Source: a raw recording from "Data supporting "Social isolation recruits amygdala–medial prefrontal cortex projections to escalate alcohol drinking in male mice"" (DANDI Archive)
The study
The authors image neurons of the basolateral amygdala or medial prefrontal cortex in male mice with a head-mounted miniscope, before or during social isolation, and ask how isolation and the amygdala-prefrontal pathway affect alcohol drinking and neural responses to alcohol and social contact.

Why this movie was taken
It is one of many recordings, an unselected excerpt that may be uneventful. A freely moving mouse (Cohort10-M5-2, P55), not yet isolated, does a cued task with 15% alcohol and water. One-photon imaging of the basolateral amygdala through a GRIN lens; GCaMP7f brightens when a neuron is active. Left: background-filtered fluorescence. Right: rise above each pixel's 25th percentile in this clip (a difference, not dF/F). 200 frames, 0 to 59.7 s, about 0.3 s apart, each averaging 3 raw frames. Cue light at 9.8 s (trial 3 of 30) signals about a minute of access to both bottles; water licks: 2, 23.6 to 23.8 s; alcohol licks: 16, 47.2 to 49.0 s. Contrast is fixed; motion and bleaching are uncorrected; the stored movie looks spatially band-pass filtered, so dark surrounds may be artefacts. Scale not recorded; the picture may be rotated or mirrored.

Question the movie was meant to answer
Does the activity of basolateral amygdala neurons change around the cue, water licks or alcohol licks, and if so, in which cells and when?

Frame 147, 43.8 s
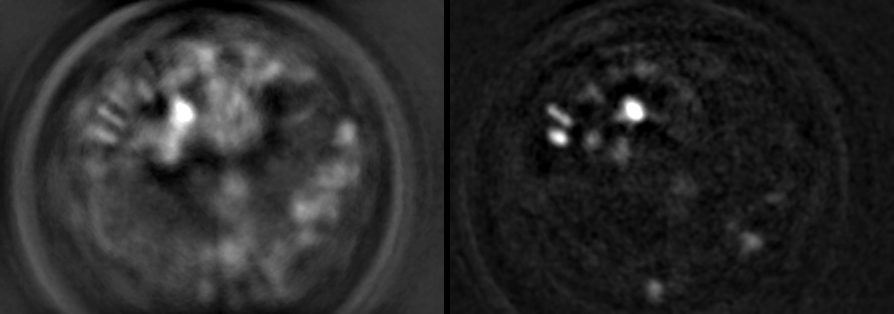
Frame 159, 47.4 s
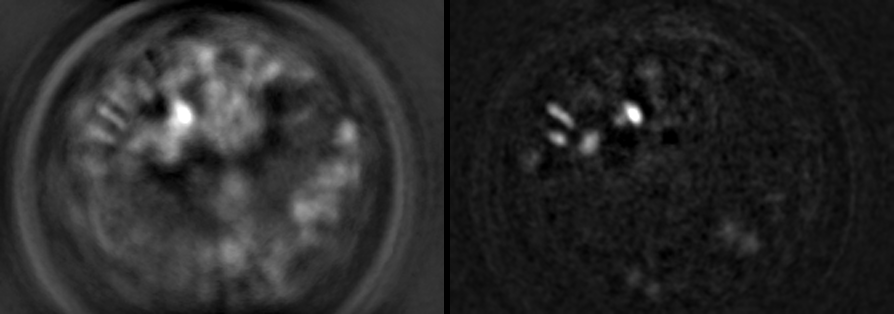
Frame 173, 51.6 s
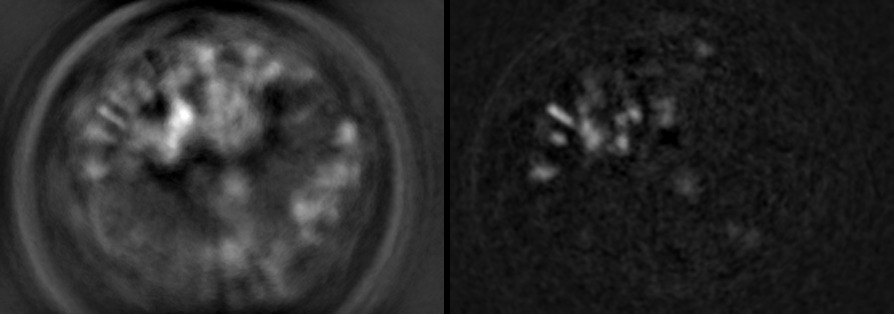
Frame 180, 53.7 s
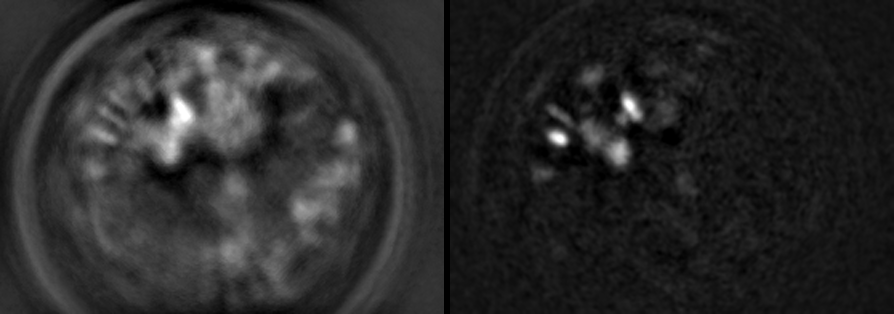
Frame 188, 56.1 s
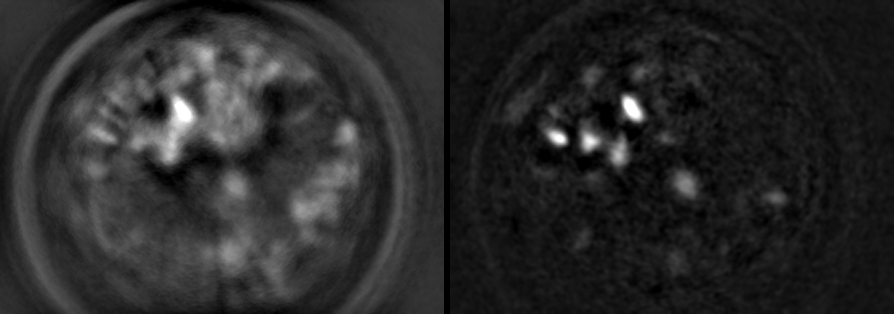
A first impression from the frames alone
A previously active cell's site drops below its own low level from the start of alcohol drinking and recovers about five seconds or more after it ends. Seen: a compact, soma-sized dark spot sits exactly on this cell's site at 47.4 s, about 0.2 s after the first alcohol lick. It is still there at 49.2, 51.0, 51.6, 52.8, 53.7 and 54.3 s, and is replaced by a faint rise by 56.1 s. The notes discuss the dark zone at the lower-tip cell but not this one. The same cell was near its brightest 3 to 5 s after the water licks. Established: a fall in GCaMP signal can reflect fewer spikes in a cell that had been firing tonically, and some amygdala neurons are reported to decrease firing during consumption. Inference: this may be a decrease-type response to alcohol, with opposite sign to its activity after water. Against an artefact, the dip is already visible at 47.4 s, before the small patch above it rises at 48.3 s, so that patch's filter surround cannot start it. Caution: one bout, the onset may slightly precede licking, and the difference image is relative to the 25th percentile of this clip.

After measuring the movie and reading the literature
Dark spot is mainly a fading cell's tail
One brain cell that looked as if it switched off when the mouse drank alcohol had mostly been fading for about 19 seconds already, and only a small extra dimming (about 4% of the fade, one drinking bout) coincides with the drinking, too little to tell from chance or from neighbouring cells.

First, what was not tested: this cell over all 30 trials, in unfiltered data, against shuffled licks. That cannot be done here, so the claim concerns 1 cell and 1 alcohol bout. One test I could run went partly against my reading and is given below.

The cell and the dark spot are real. The cell flares with peaks near 4, 19 and 27-28 s, and its site is dark from about 47 s until a new flare at 54.9 s. Did it turn off when the mouse drank?

Mostly not. In the absolute-intensity panel it fell from about 91 to 62 raw units after the last flare. It passed the 25th percentile, the zero of the difference panel, at 40.5 s, 6.7 s before the first lick. One exponential (8.5 s) describes 99% of the variance to 54.8 s. Apparent onset moves from 36.0 to 40.5 to 47.4 s as the reference percentile goes from 50 to 25 to 10. Before licks the spot is black only intermittently, and it becomes continuously black from about 47 s. Excerpting 60 s, the percentile subtraction and the clip at -2.5 therefore could, and largely did, produce the spot. Averaging of 3 frames could not; spatial filtering could contribute.

A small extra fall remains. Predicted from earlier data, the cell is 1.26 units low at lick onset, about 4% of the decay, and this is the most negative of 50 pseudo-onsets. Those windows overlap heavily. Two larger local steps occurred at 33.6 and 33.9 s without licks, and three neighbouring sites dim at 46.8-47.1 s too. A weak alcohol response or crosstalk would both fit. Its cause is untested.

The opposite sign to water is not supported: 1 of 4 main rises followed water licks, 3 of 4 did not. Motion and field mean are steady.

Similar dark episodes occur at 11 of 32 sites here and in 4 of 4 other movies, one without alcohol licks. Of 12 testable episodes here, 8 followed a flare at the same site and 4 did not. In the 3 other alcohol movies 6 began near lick onset against 2.8 expected (p=0.08); including this movie 8 against 3.2 (p=0.02), window-dependent. That hints at, but does not establish, a repeatable response.

The nearest work is the source paper, PMC13633117, which keeps negative transients and clusters alcohol responses; its figures could not be seen. Reward inhibition in BLA is known (PMC6281657). Nothing new is established. I judge the spot mainly a decay tail exaggerated by display baseline, with 85% confidence.

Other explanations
1. True decrease-type alcohol response. For: the -1.26-unit residual at 47.1 s ranks first of 50, and clipping becomes sustained from 47.4 s. Against: it is 4% of the decay; larger local steps occur twice without licks (33.6, 33.9 s); the fall starts at 46.5-46.8 s, just before the first lick; one bout. As main cause 0.05; as a small added component 0.2.

2. Neighbour crosstalk or filtering as source of the small step. For: other sites dim together at 46.8-47.1 s (patch above 72.9 to 70.7, large cell 125.0 to 123.2, lower tip 69.9 to 69.0), and the patch above then rises to 78.7 at 48.9 s with r=-0.46 to the site over about 40-55 s. Against: the dim spot persists at 54 s when that patch is back near 70.5. As main cause of the spot 0.05; as contributor to the small step 0.4. Not separable in filtered data.

3. Motion, focus or bleaching. Shift at most 0.3 px and near zero at 155-185; flat field mean; new transient at 55 s. 0.02.

4. Approach-related silencing before drinking. The fall precedes licking, but cannot be told from the transient's tail, and no behavioural track was available. 0.05.

5. Opposite sign to water. 1 of 4 main rises (from 25.8 s) followed the two water licks by about 2 s; 3 of 4 (near 0-3, 16.5 and 54.9 s) did not. One water event cannot establish a response.

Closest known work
Nearest: PMC13633117 (opened, passages). Same dataset and task, heterogeneous BLA alcohol responses over many bouts; differs in extracted cells and averaging, and does not describe this dip in the passages read.
PMC10984017 (opened, passages): its earlier preprint; same differences.
PMC6281657 (opened, passages): BLA calcium imaging; under 5% of neurons inhibited by water reward or air puff before learning, markedly more after. Same region and sign; no alcohol, many trials with statistics.
PMC11033178 (opened, passages): rat central amygdala units during alcohol drinking, mainly decreases at approach and exit; different nucleus, species and method.
PMC10942609 (search abstract only, not opened): cholinergic suppression of amygdala neurons; not tested here.
Left as new: nothing established.

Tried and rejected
Annulus subtraction: enlarges the lick residual to -2.6, but the annulus rises near 47-48 s, so it is reported, not relied on. Discs of 4, 6 and 8 px agree. Motion and visible bleaching rejected. Dark episodes in this movie: 13 at 11 of 32 sites, two starting within 1 s of the first alcohol lick (this site and the lower tip); 0.39 expected for a random time. So the detector recovers known cases and this excess, though small, runs against my reading. Cross-movie test: several windows tried, episodes not independent, rec_16131758 moves up to 1.4 px. Corrected in this version: the earlier wording that over half the spot was clipped throughout 44.4-45.6 s was wrong; clipping fluctuated.

